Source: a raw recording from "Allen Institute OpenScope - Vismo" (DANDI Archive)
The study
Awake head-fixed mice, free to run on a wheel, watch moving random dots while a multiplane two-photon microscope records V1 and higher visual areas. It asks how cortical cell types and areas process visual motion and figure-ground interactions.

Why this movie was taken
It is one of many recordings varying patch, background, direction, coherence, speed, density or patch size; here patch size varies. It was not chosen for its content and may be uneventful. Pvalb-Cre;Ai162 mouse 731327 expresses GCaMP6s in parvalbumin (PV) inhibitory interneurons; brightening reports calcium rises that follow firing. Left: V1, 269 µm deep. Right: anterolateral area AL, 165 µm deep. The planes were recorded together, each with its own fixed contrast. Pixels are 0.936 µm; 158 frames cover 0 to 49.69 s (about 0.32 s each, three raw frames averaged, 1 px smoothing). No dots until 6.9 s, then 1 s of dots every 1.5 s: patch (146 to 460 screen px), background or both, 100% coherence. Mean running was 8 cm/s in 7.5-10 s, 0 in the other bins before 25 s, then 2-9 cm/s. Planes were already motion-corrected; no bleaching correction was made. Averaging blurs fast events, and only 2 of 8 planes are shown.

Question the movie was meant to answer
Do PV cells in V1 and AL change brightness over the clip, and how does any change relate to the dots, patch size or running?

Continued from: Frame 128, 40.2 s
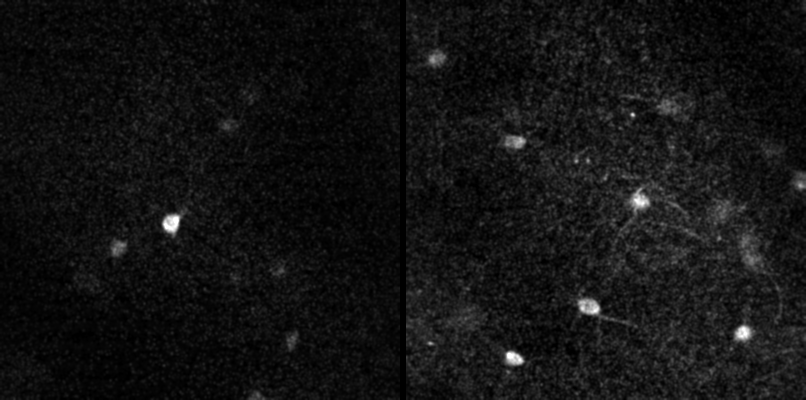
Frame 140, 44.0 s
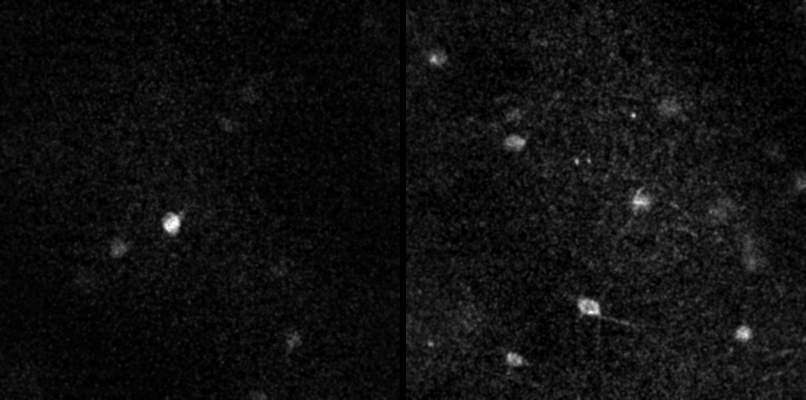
PV cells in both areas drift lower as running slows, with one brief recovery in AL. Mean speed falls from 9 to 3 cm/s in the 40-42.5 s bin and then is 6. By 44.0 s the compact cell beyond the ring-shaped one has lost about half its 40.2 s signal, the near-edge soma and the central soma about a third, and AL neuropil about a fifth. In V1, the main soma stays bright but loses about an eighth, and its neighbours lose a third or more.

Lower locomotor drive fits the early part of this fall in both areas, although calcium does not recover when mean speed rises again. Adaptation or bleaching could add to it.

Around 42.1-42.4 s AL partly rebounds: the ring-shaped soma regains over half of its 41.5 s signal, the central soma about a quarter and a compact cell far from the arbor most of what it had lost, while the beyond-ring cell barely joins. This follows the dots of 41.4-42.4 s, so a visual response is possible, but the presentations of 39.9 and 42.9 s brought none, and these used the smallest or next smallest patches. The ring-shaped cell's neurite lengthens with its soma and a faint soma emerges beside another cell, so a focal shift probably contributes.

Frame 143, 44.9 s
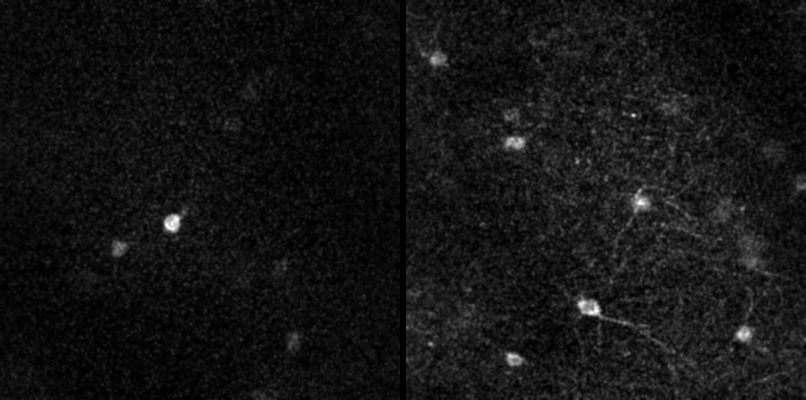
PV cells in both areas brighten again as dots resume. From their low at 44.3 s, the AL somata gain about 20% by 44.9 s, one compact cell far from the arbor gains about 80%, and AL neuropil rises by over a third. In V1, the nearest neighbour gains over half, while the main soma changes little. AL's earlier dimming has begun to reverse.

A full background of dots without a patch starts at about 44.4 s, and the rise follows within about 0.2-0.5 s, early but similar to the AL rise at the first dots of the clip. Visual drive is therefore plausible, on top of continued running (mean 6 cm/s), whose finer changes in speed are not known. One presentation cannot separate them, and there is no patch here to test.

Tissue movement also contributes: the central cell's descending process and side branches, the ring-shaped cell's long neurite and the near-edge cell's curved process are blurred or absent at 44.3 s, emerge by 44.6 s and are clearest at 44.9 s. Processes of several cells appearing together suggests that the plane came into focus, which could inflate the somatic gains in AL.

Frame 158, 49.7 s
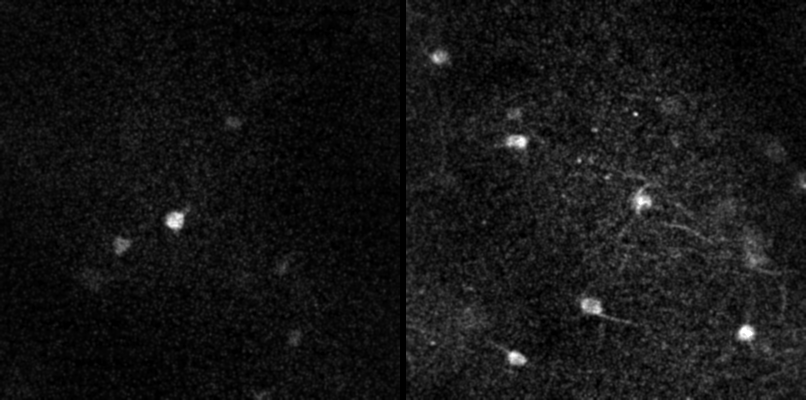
PV cells in both areas rise twice late in the running bout, so the decline noted at 44.0 s was not simply bleaching. First, around 46.2-47.2 s, the near-edge soma, the compact cell beyond the ring-shaped one, compact cells far from the arbor, the main V1 soma and its nearest neighbour all brighten, during and after the dots of 45.9-46.9 s, which combine the largest patch with a background. Most then ease by 48 s. From 48.7 to 49.7 s the near-edge, central and beyond-ring somata brighten strongly, overlapping the large-patch dots from 48.9 s, while the ring-shaped soma dims and V1 is nearly flat.

Both rises fit visual drive on top of running, although mean speed is only 2 cm/s in the last bin. The small patch at 47.4 s brought no shared rise. A process appears beside the cell beyond the ring-shaped one, so focus contributes too.

Overall, large calcium changes accompanied running in both areas, but dots mattered as well: AL rose with the first dots before any movement, and the main V1 soma stayed far above its pre-dot level through stillness. Responses to individual presentations were small. In V1 they tended to be larger for the largest patch, a weak hint from few trials. Two running bouts cannot prove causation.

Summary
PV interneurons receive thalamic and local excitation and inhibit nearby pyramidal cells, setting response gain. Before dots or running (0-6.9 s), overall calcium was low, with brief rises in single cells. As the first dots appeared, AL neuropil and several AL somata rose by 7.0-7.3 s, before the tissue moved. The main V1 soma climbed steeply from about 7.6 s, when running began, to about five times its starting brightness by 10.8 s, and more AL cells joined by 9.8 s. After the mouse stopped, both areas stayed high through the third dots, then AL fell to its starting level by about 15 s, while the main V1 soma levelled off at about two and a half times its pre-dot brightness through further dots in stillness. Three AL cells rose briefly around 21-23 s.

When running resumed, V1 rose from about 26.0 s, the near-edge AL cell from 26.9 s and most other AL cells from 28.2-29.8 s. As mean speed rose to 7-9 cm/s after 35 s, three AL cells climbed to their highest level of this second bout by about 39-40 s, and both areas eased as it dropped to 3 cm/s. Two later rises followed, around 46-47 and 49-50 s. AL arbors came and went throughout, largely because tissue moved through focus.

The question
Partly answered. PV cells changed brightness in both areas. Running: the large rises at 7.6-10 s and after 26 s, and the rise and fall around 35-42 s in some AL cells, accompany running, and V1 began its second rise in a break between dots. Other work also found V1 PV cells more active during locomotion [PMC5030095]. Dots: AL rose with the first dots before movement, the main V1 soma stayed raised through dots in stillness, and in recordings from this mouse with no measured running the same cells also brightened once dots began. So dots alone can raise PV calcium, although arousal without running is not excluded. Responses locked to single presentations were small: the near-edge AL soma was about 8% brighter during dots in stillness, weakly above noise. A faint brightening in step with dots also reached nearly cell-free regions, which may be out-of-focus fluorescence or stray light. Patch size is not settled. V1 responses were larger for the largest patch (six presentations, p about 0.03, one of several tests), AL showed no clear trend, and a second patch-size recording gave little support. Running may also move the tissue.

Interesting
1. The main V1 PV cell stayed raised throughout 15 s of stillness, first near its peak until about 13 s, then on a plateau well above its pre-dot level, while AL cells returned to baseline. Slow arousal decay may explain the first part and continued dots the plateau. Moderately sure of the persistence, less of its cause. Test: record pupil size and running speed, stop the dots during stillness, and deconvolve the calcium.

2. The order of the areas reversed between bouts: AL rose first with the dots at 7 s, V1 about one to three seconds before AL at the second run onset. Visual drive may reach these AL cells quickly while state-related drive reaches V1 first, or depth differences matter. Low confidence, with few cells and shifting focus. Test: align many dot and run onsets at matched depths, with a calcium-independent red marker to correct for movement.

3. AL PV cells differed. The central and ring-shaped cells and the compact cell beyond the ring-shaped one followed running speed in the second bout, while the near-edge cell and compact cells far from the arbor did not. In V1, other work found both positive and negative correlations with running speed among PV cells [PMC5946730]. These may be PV subtypes or receive different inputs. Low to moderate confidence, because focus could contribute. Test: repeat with volumetric imaging, then identify the cells by transcript and morphology.

